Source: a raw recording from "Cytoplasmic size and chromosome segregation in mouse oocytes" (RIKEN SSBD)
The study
The authors artificially decrease (halve) or enlarge (double) the cytoplasm of mouse oocytes, film controls alongside, and test whether cytoplasmic size affects the spindle and chromosome segregation in meiosis I.

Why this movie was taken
It is one recording of many made to compare oocytes of different cytoplasmic size. The file name links it to Figure 1C; whether this oocyte is halved, doubled or control was not recorded. Live confocal imaging. Left panel: fluorescence, a maximum projection of 11 planes 4 µm apart. The archive names no markers: green (EGFP channel) is probably spindle microtubules and magenta (mCherry channel) probably chromosomes, both inferred. Right panel: transmitted light, middle plane only. Scale 0.119 µm per pixel, a field of 53 µm, so the whole oocyte may not be in view. 200 frames, about 5.04 min apart, 0 to 1003 min; the stage at the first frame is not recorded. Whole-field jumps are probably the microscope re-centring on the chromosomes. Images are smoothed, gamma 0.8, with one fixed contrast per channel, so a weak channel can show mostly background; bleaching is uncorrected. 26 frames are missing and black.

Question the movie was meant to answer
How do the spindle and chromosomes behave over time in an oocyte of a given cytoplasmic size, and does size make a difference?

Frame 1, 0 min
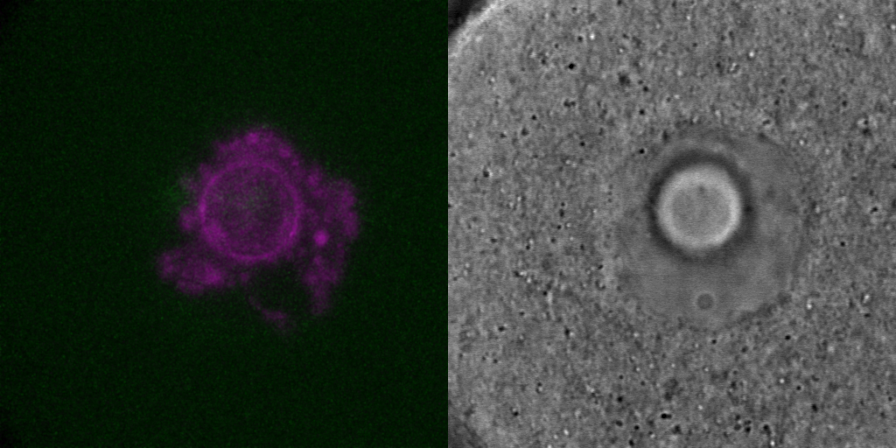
The system is a mouse oocyte held in prophase I, its homologous chromosomes already recombined and paired inside a large nucleus, the germinal vesicle. In such oocytes, high cAMP keeps CDK1 low. Once CDK1 rises, the nuclear envelope breaks down and the chromosomes condense. Microtubules then build a spindle from many organizing centres, without centrioles. Actin usually carries this spindle to the cortex, where homologues separate and half go into a small polar body. The experiment asks whether cytoplasmic volume alters spindle assembly and segregation, perhaps by changing the concentration of nuclear factors released at breakdown or of checkpoint signals from kinetochores.

This oocyte has not yet resumed meiosis visibly. The germinal vesicle is intact, a smooth, granule-free area about 22 µm wide with one large nucleolus about 10 µm across. The probable chromosome marker rings that nucleolus and forms diffuse clumps through the nucleus, so chromatin is not yet packed into separate bivalents. A chromatin rim of this kind is typical of fully grown, transcriptionally quiet oocytes. The probable microtubule marker is weak and diffuse, with no spindle; a faint patch beside the nucleus could be an organizing centre. The cell extends beyond the field, so its size class cannot be judged.

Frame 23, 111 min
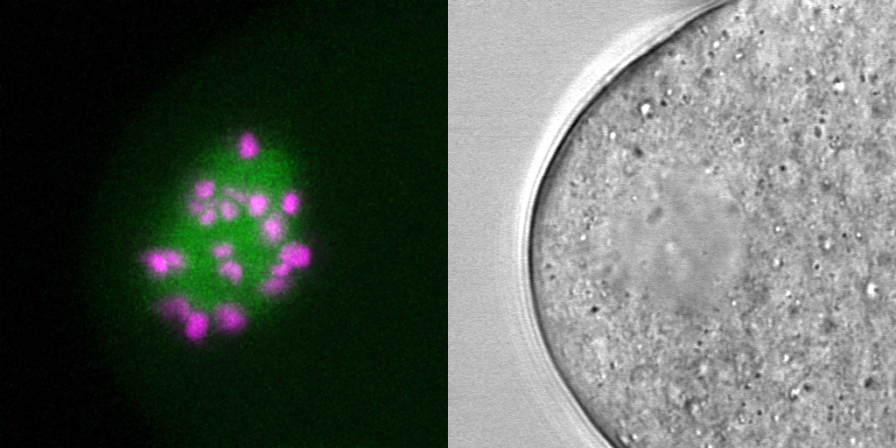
The oocyte has resumed meiosis and entered early prometaphase. Its germinal vesicle was intact at 40 min, but by 45 min the envelope had gone and the nucleolus was a shrunken remnant; by 55 min the chromatin had contracted into a tight tangle. Rising CDK1 activity, inferred here, drives these changes. Nuclear contents have therefore mixed with the cytoplasm, the step at which cell volume could begin to dilute them.

Microtubules were organised before breakdown: the faint patch beside the nucleus had become a perinuclear arc on its cortical side by 35–40 min, as expected of active organizing centres. Afterwards a weak signal lay among the clustered chromosomes, then a bright focus appeared on their interior side by 66–71 min. A cone joined the two by 76 min and became a rounded mass by 111 min. Chromosomes probably promote this growth through Ran-GTP, alongside organizing centres. As the mass grew, the cluster opened into compact bodies, probably bivalents, many at its edge, as on the apolar microtubule ball of other mouse oocytes. No clear poles or metaphase plate exist yet.

The chromosomes lie about 7–8 µm from the nearest visible cortex, but the nucleus was already off-centre before breakdown, so this is not evidence of spindle migration.

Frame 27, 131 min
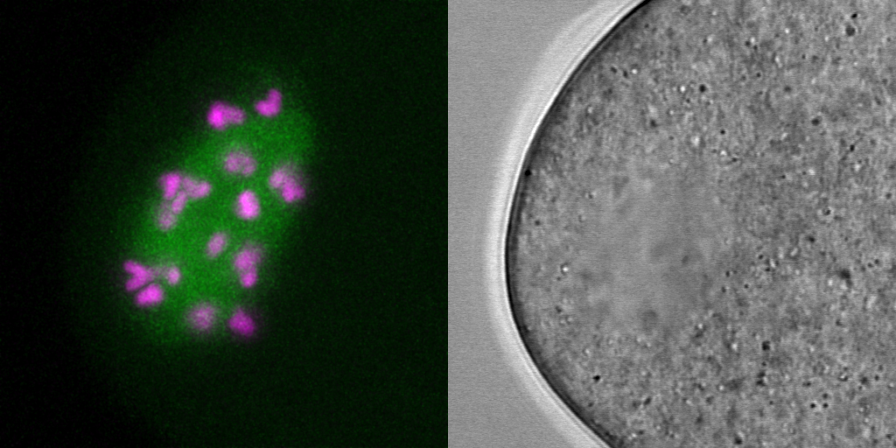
The microtubule mass is losing its round form and becoming an elongated, early bipolar-like spindle. Its chromosome-bearing length grew from about 22 to 27 µm, mostly by 126 min, while its width changed little, and the granule-poor cytoplasm around it lengthened too. In other mouse oocytes, kinesin-5 slides antiparallel microtubules apart while organizing centres sort toward opposite ends. That probably happens here, although an already elongated mass turning into the projection plane could contribute. Neither end is yet clearly focused into a pole.

The chromosomes remain spread along almost the whole structure, including near its ends, so they have not congressed to a plate. Several now show lobes or V-shapes, consistent with bivalents condensing and turning, but stable kinetochore attachment cannot be judged.

The long axis lies obliquely, closer to parallel with the nearby cortex than pointing at it. The nearest chromosomes stay about 7–8 µm from that cortex, so the spindle is reshaping without detectable migration.

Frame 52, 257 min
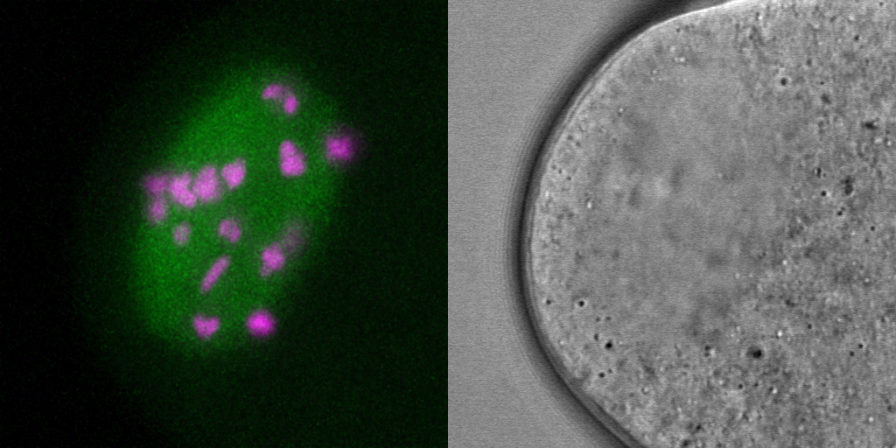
The spindle continues to enlarge, and its bivalents keep moving without settling onto a metaphase plate. Chromosomes spread to about 35 µm along the axis by 171–192 min, then fell back to about 28–30 µm. Meanwhile the microtubule mass broadened into a blunt-ended barrel, so the poles still do not look focused.

Between 171 and 217 min, several bivalents near the middle became rod-like along the spindle axis, as expected if microtubules were pulling their homologues toward opposite ends. By 217 min they formed a loose midzone band, with other bivalents left near both ends. That band did not last: at 257 min a row sits on the cortical side while others remain scattered. Attachments are therefore probably still being made and corrected, although projection and spindle rotation could exaggerate the rearrangement. Loosely focused poles might contribute, but cell size remains unknown.

Homologues show no collective separation, and the nearest chromosomes remain about 7–8 µm from the cortex, so neither anaphase nor clear migration has begun.

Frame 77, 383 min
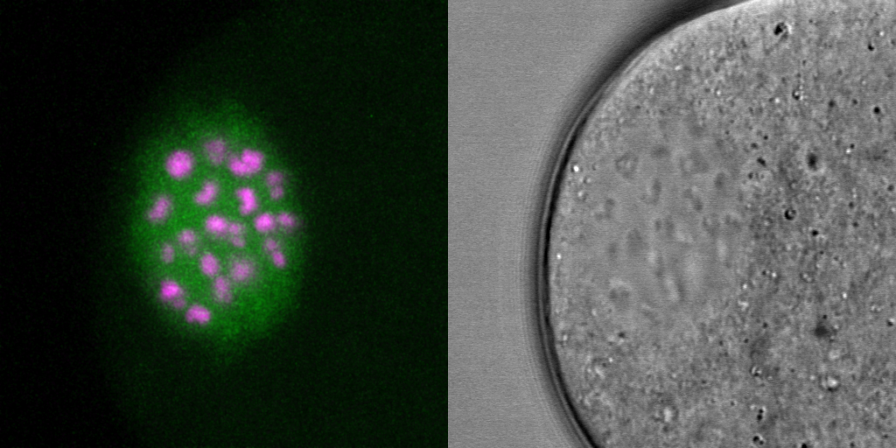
The bivalents gather into a broad midzone band, and the spindle then probably tips partly toward the viewing direction. Between 277 and 297 min, the chromosomes' spread along the axis fell from about 27 to 18 µm, bringing several rod-like bivalents inward and leaving chromosome-poor microtubules at both ends. The band lasted through 323 min, consistent with congression as kinetochore–microtubule attachments become more balanced.

From 343 min the bodies look scattered again, but this probably shows an imperfect plate at an angle rather than lost alignment. The microtubule profile shortened from about 35 to 26 µm while staying about 19 µm wide, many rods became rounded, and numerous chromosomes came into focus together in the single transmitted-light plane. Spindle shortening with renewed dispersal remains possible.

About 20 bodies are distinguishable, matching the mouse's 20 bivalents and arguing against anaphase. The chromosome set has also moved slowly toward the visible cortex: its centre lies about 14 µm away, against about 18 µm at 277 min, and its nearest member about 5 µm away. Gradual spindle migration is therefore likely, although rotation of the set could account for part of the change.

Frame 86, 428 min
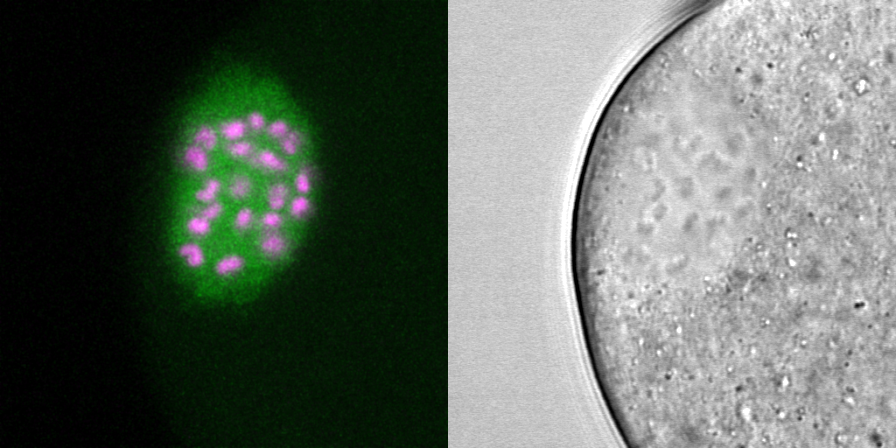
The oocyte keeps all its bivalents unseparated, probably on a plate seen nearly face-on while the spindle tips partly back toward the image plane. Until 403 min the spindle profile was almost round, about 24 × 19 µm, and most bodies came into focus together in the single transmitted-light plane. From 413 min, chromosome-poor microtubules reappeared at the spindle's ends, most clearly at one, while its profile lengthened to about 27 µm and narrowed to 16–17 µm. The chromosomes' spread shortened only slightly, to about 19–20 µm.

By 423–428 min many bivalents outline the spindle, with fewer in its core. In other mouse oocytes they form a surface belt at the future equator before aligning [PMC12457643]; a belt or plate viewed close to its axis would fit this view, but the projection cannot separate the two. The probable microtubule signal also brightens, suggesting denser polymer, although depth could change its intensity.

About 20 bodies remain, without collective homologue separation. Their centre lies about 13 µm from the cortex, against 14 µm at 383 min, and the nearest about 4–5 µm, so the slow approach probably continues.

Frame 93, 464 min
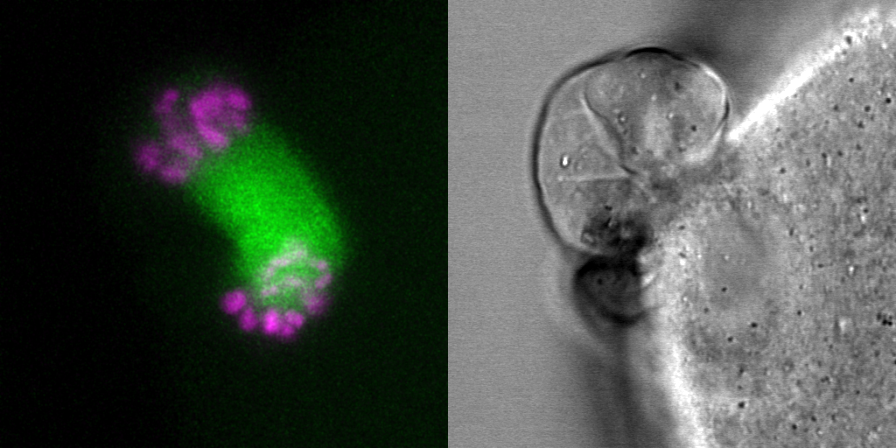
The oocyte has entered anaphase I and is extruding its first polar body, about 6.7 h after nuclear breakdown. Through 438 min its bivalents stayed whole; by 444 min there were about 30 or more smaller rods, so homologues were coming apart. In other oocytes, APC/C triggers this by destroying securin and cyclin B1, freeing separase to cut arm cohesin. Two chromosome sets were already about 12 µm apart at 449 min, when the cortex first bulged, and 19 µm at 454 min, reaching only about 22 µm by 464 min while each set compacted. No laggards are visible between them, but equal segregation cannot be counted.

Microtubules persist as a dense, bent midzone. One set lies in the lobed, roughly 22 µm protrusion, the other in the oocyte; the midzone still spans the neck, so abscission is probably incomplete.

Separation and bulging began within about 5 min of each other. In other mouse oocytes, CDK1 inactivation at anaphase triggers cytoplasmic actin that drives the spindle into the cortex and makes it protrude [PMC6168559]; that probably happens here, though actin is unlabelled. The quick split of an apparently scattered array also supports a metaphase plate seen nearly face-on.

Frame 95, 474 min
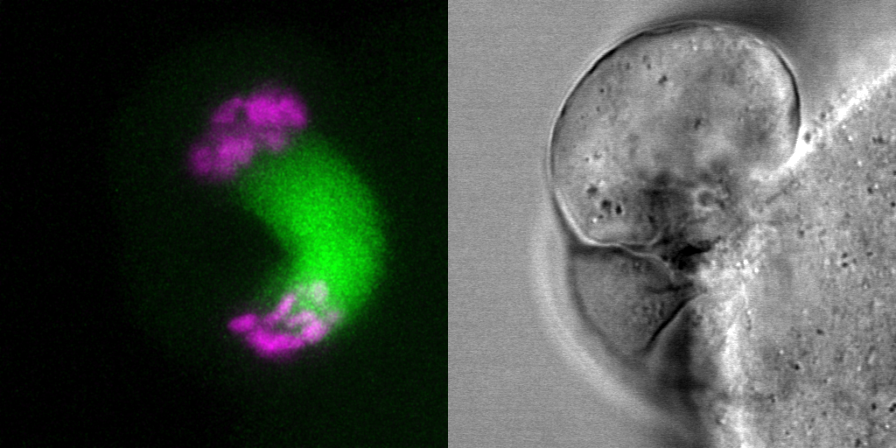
Cytoplasm is pushing out into the polar-body protrusion faster than the chromosomes are separating. In 10 min the main lobe widens from about 23 to 30 µm, its internal partitions disappear and granules now fill it, while the smaller folded lobe beside it also expands. The likely driver is actomyosin contraction squeezing cytoplasm through a patch of weak cortex, though focus may change the apparent folds.

The chromosome sets edge only from about 22 to 23 µm apart, so their separation has slowed. Each set looks flatter, probably from compaction plus rotation as the midzone bends into a C shape. Its microtubules stay about 12 µm wide, with no narrow midbody, so the furrow has not pinched them and abscission is incomplete.

One set lies well inside the main lobe. The other now overlaps the oocyte's edge near the folded lobe, so its placement inside the oocyte is uncertain. With the spindle lying almost along the surface, each set may be acting on its own patch of cortex.

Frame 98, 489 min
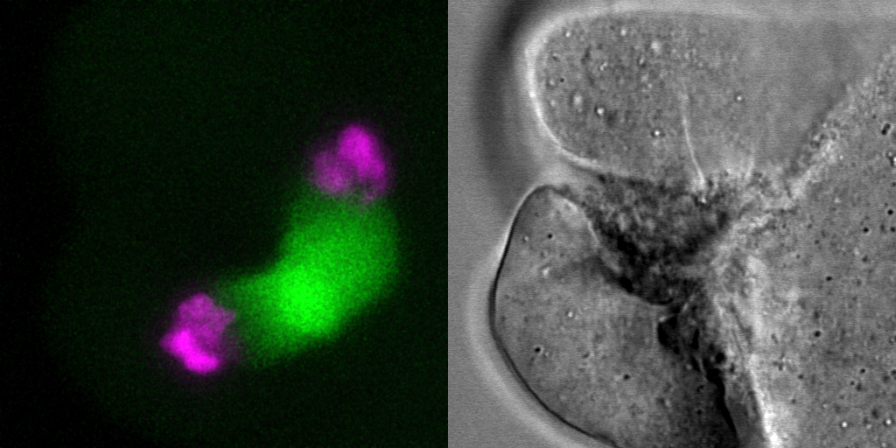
The two homologue sets are moving apart again, and each now lies over a different cortical lobe. Their centres go from about 23 to 27 µm apart, almost entirely after 479 min. Sliding of midzone microtubules probably contributes, but the spindle also rotates, so some of the gain could be projection. Both sets pack into clumps about 9 µm wide, with few separate rods still resolvable.

The second lobe swells from about 14 to at least 20 µm wide while the main lobe flattens, so cytoplasm is probably being pushed into it, though focus may add to the change. One set overlies this second lobe and the other the base of the first. In mouse meiosis II, a protrusion likewise rises above each chromosome set when the spindle lies parallel to the surface [PMC8448345]; something similar probably happens here in meiosis I.

Microtubules between the sets remain bent and about 12 µm wide without a midbody, so abscission has not occurred.

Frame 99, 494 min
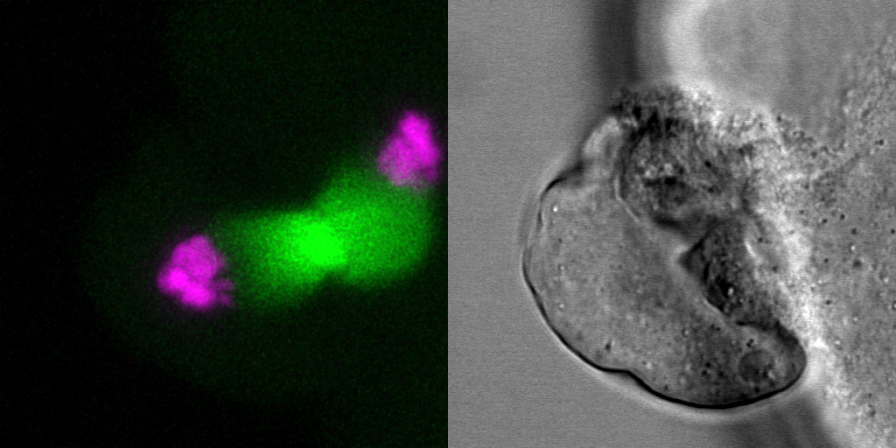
The dividing oocyte shows the first clear sign of pinching its spindle midzone, while the lobe that had protruded first sinks back. In one 5-min step the probable microtubule bundle, about 12 µm wide and smoothly bent, gains a notch on each side. It narrows to about 8–9 µm at this waist, where its signal is brightest, and straightens as the spindle turns by about 20°. In other dividing cells, the midzone activates RhoA and so builds an actomyosin ring, which gathers antiparallel microtubules together. That probably happens here, although the ring is unlabelled. With no thin midbody yet, abscission has not occurred.

The homologue sets move from about 27 to 30 µm apart. The set beneath the first lobe now projects onto the oocyte side, while the other stays in the second, crescent-shaped lobe. The faint cytoplasmic signal, projected through the depth imaged, puts the first lobe's margin about 10 µm behind the crescent's tip; they were level at 489 min, so focus alone does not explain the retreat. In mouse meiosis II, spindle rotation similarly leaves one protrusion as the polar body while the other collapses [PMC8448345]. The set that first lay in a protrusion is therefore probably the one being kept.

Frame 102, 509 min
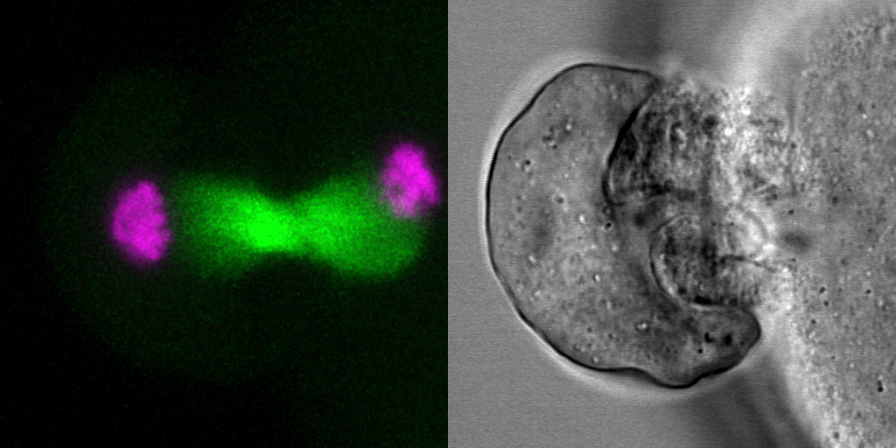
The oocyte continues polar-body cytokinesis, but ingression is slow: the waist in its spindle midzone narrows only from about 8 to 6–7 µm, while the abrupt notch becomes a smooth hourglass. A contractile ring gathering antiparallel microtubules would explain this. With the waist still several micrometres wide and no midbody, the cells have not abscised.

The homologue sets drift from about 30 to 32 µm apart, and the spindle turns a further 20° as it straightens. Continued microtubule sliding is probable, although rotation may add to the distance. The first lobe goes on retreating: its margin falls to more than 20 µm behind the crescent's tip and merges with the oocyte's outline.

One set lies within the crescent-shaped polar body. At 499–504 min the other half-spindle coincides with a smooth, granule-free zone inside the oocyte, so only one set is leaving. The faint cytoplasmic signal shows the polar body as a rounded mass about 37 µm wide, so the crescent is probably a section through a cap wrapped around the neck. The rounded folds on its concave side flank the waist and may be furrow cortex.

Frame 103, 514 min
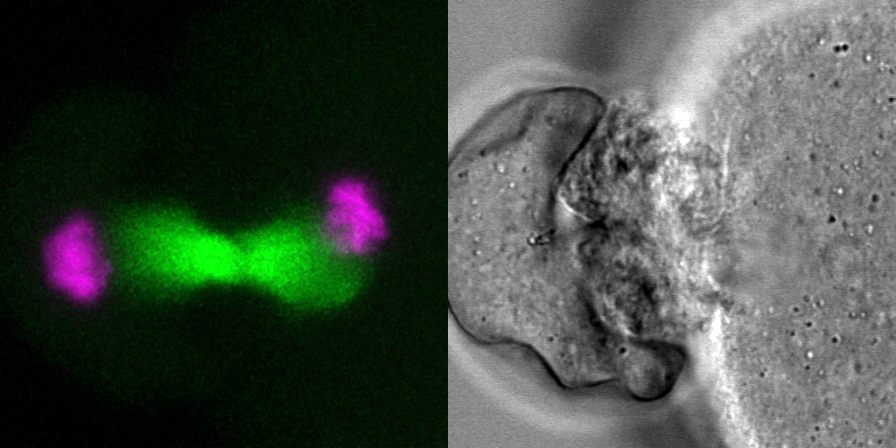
The oocyte keeps constricting the spindle midzone slowly. The waist is now about 5.5–6 µm wide, barely narrower than before, but a slightly dim band crosses it between two bright microtubule flanks. In other dividing cells, proteins such as PRC1 pack onto overlapping antiparallel microtubules and can exclude a tubulin label, leaving a dark midbody zone. This could be its early stage, but a thinner bundle would also look dimmer. The cells remain connected by a bundle too thick for a mature midbody, so abscission is not near.

The homologue sets drift from about 32 to 34 µm apart, little more than measurement error, so any remaining anaphase movement is slow. The inner set and part of its half-spindle overlie a granule-poor zone inside the oocyte, the other set lies in the polar body, and the waist falls between them, strengthening the reading of normal one-set extrusion.

The polar body's margin becomes uneven and its tip rounds into a small lobe, perhaps from cortical contraction, though a focus shift may contribute.

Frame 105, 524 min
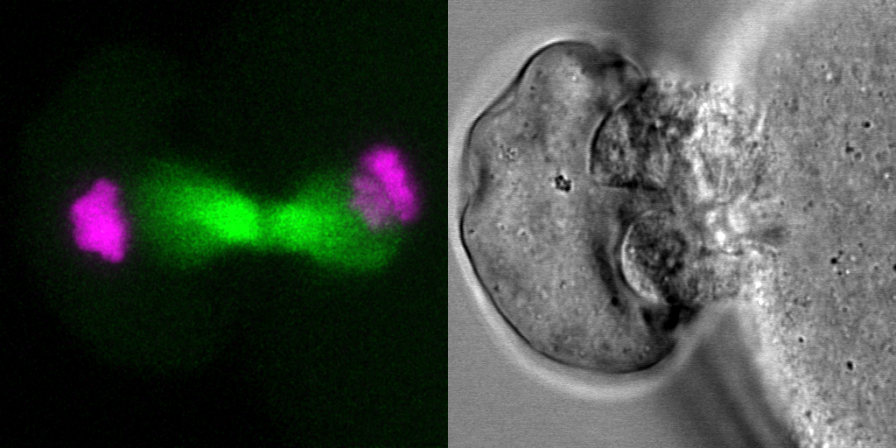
The oocyte's spindle midzone is maturing toward a midbody without obvious further pinching. The dim band across the waist becomes steadily more distinct through 519 and 524 min, between two bright microtubule flanks, while the bundle stays about 5–6 µm wide. Thinning alone therefore no longer explains the band well, which favours a dense antiparallel overlap excluding the label, although local microtubule loss is also possible. Microtubules fade toward the chromosomes, most clearly in the polar-body half-spindle, so polymer is probably being lost there while bundled midzone microtubules remain. The cells are still connected.

The homologue sets stay about 34–35 µm apart, so anaphase movement has nearly stopped.

The polar body regains a smooth convex margin: its small terminal lobe shrinks by 519 min and is gone by 524 min, and the indentations flatten. Bleb-like retraction as the cortex rebuilds could do this, though refocusing may contribute. Two rounded folds still flank the spindle's passage, consistent with furrow cortex, but their identity is uncertain.

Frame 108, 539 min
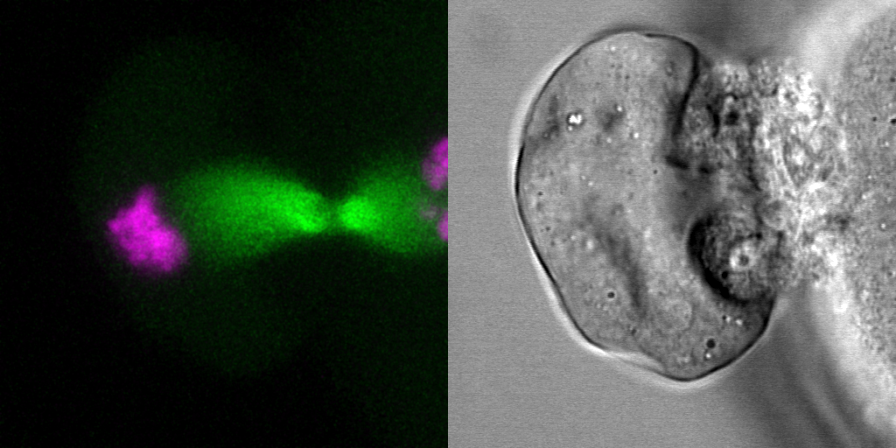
The oocyte resumes pinching the spindle midzone, which now looks like a developing midbody. The waist narrows from about 5–6 to roughly 4 µm, mostly by 534 min. The dim band sharpens into a distinct gap between two bright, tapered microtubule flanks. Gathering of antiparallel bundles by the contractile ring, with crosslinkers excluding the label from the overlap, would explain both changes. The gap does not show that the cells have abscised.

The homologue sets edge from about 34–35 to 36 µm apart by 534 min, so slight midzone elongation may persist. The oocyte set opens into a loose arc with resolvable bodies while the polar-body set stays compact. This could be early loosening before meiosis II assembly, or a ring of chromosomes tilting into view; by 539 min the set is partly outside the field.

The polar body indents at its margin and forms a knob near the neck at 529 min, then rounds smoothly by 539 min. Its cortex is probably still contractile, though focus shifts may exaggerate this.

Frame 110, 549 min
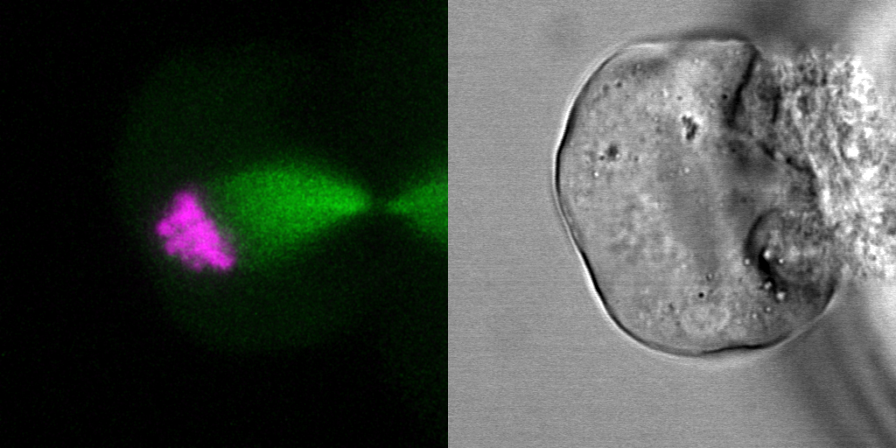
The oocyte is drawing the connection to its polar body down to a thin bridge. The waist in the midzone microtubules narrows from roughly 4 to 1.5–2 µm, already clearly thinner at 544 min. The two flanks now taper almost to points but still meet across the dim midbody gap. Ring constriction and loss of midzone microtubules probably both contribute, since the bright flanks beside the gap fade steadily. A change of depth could dim them too. The membrane bridge is not resolved, so abscission is neither shown nor excluded.

The polar-body chromosomes stay about 22 µm from the gap, so this half of the spindle is not elongating. The set looks flatter, with small bodies protruding from its edges, perhaps from rotation. The oocyte set has left the field.

The polar body rounds, its profile going from about 41 × 31 to 37 × 33 µm, as expected if cortical tension evens out, though focus contributes. In other mouse oocytes the first polar body is about 41–43% as wide as the oocyte [PMC7341875], so a body this size would suit an oocyte of 80–90 µm and does not by itself show weak asymmetry.

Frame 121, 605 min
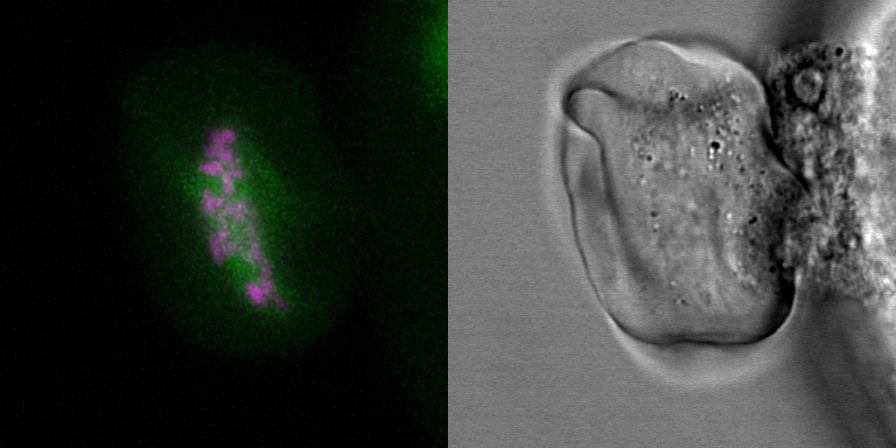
The polar body dismantles its half of the anaphase spindle, regathers microtubules around its chromosomes and probably enters a meiosis II-like state. Its microtubule cone fades steadily, is barely visible by 595 min and is reduced to a trace by 605 min. The oocyte-side flank is already faint at 559 min and lost from view by 570 min, so the bridge may be severed, but abscission itself is not visible.

Meanwhile, the polar-body chromosomes loosen from a clump about 10 µm long into a band of small, separate bodies about 22 µm long. They remain condensed, and no nucleus forms. The microtubule signal over them strengthens as the cone fades, spreading to their far side from about 565–570 min and flanking the band by 605 min. This is consistent with a sparse new array, though no poles are clear. Chromosome bodies at the field edge at 575 min, then bright microtubule signal, suggest that the oocyte builds a stronger spindle.

The rounding at 549 min was temporary: the polar body pushes out a lobe by 559 min, then folds and elongates to about 28 × 36 µm, probably through uneven cortical contraction.

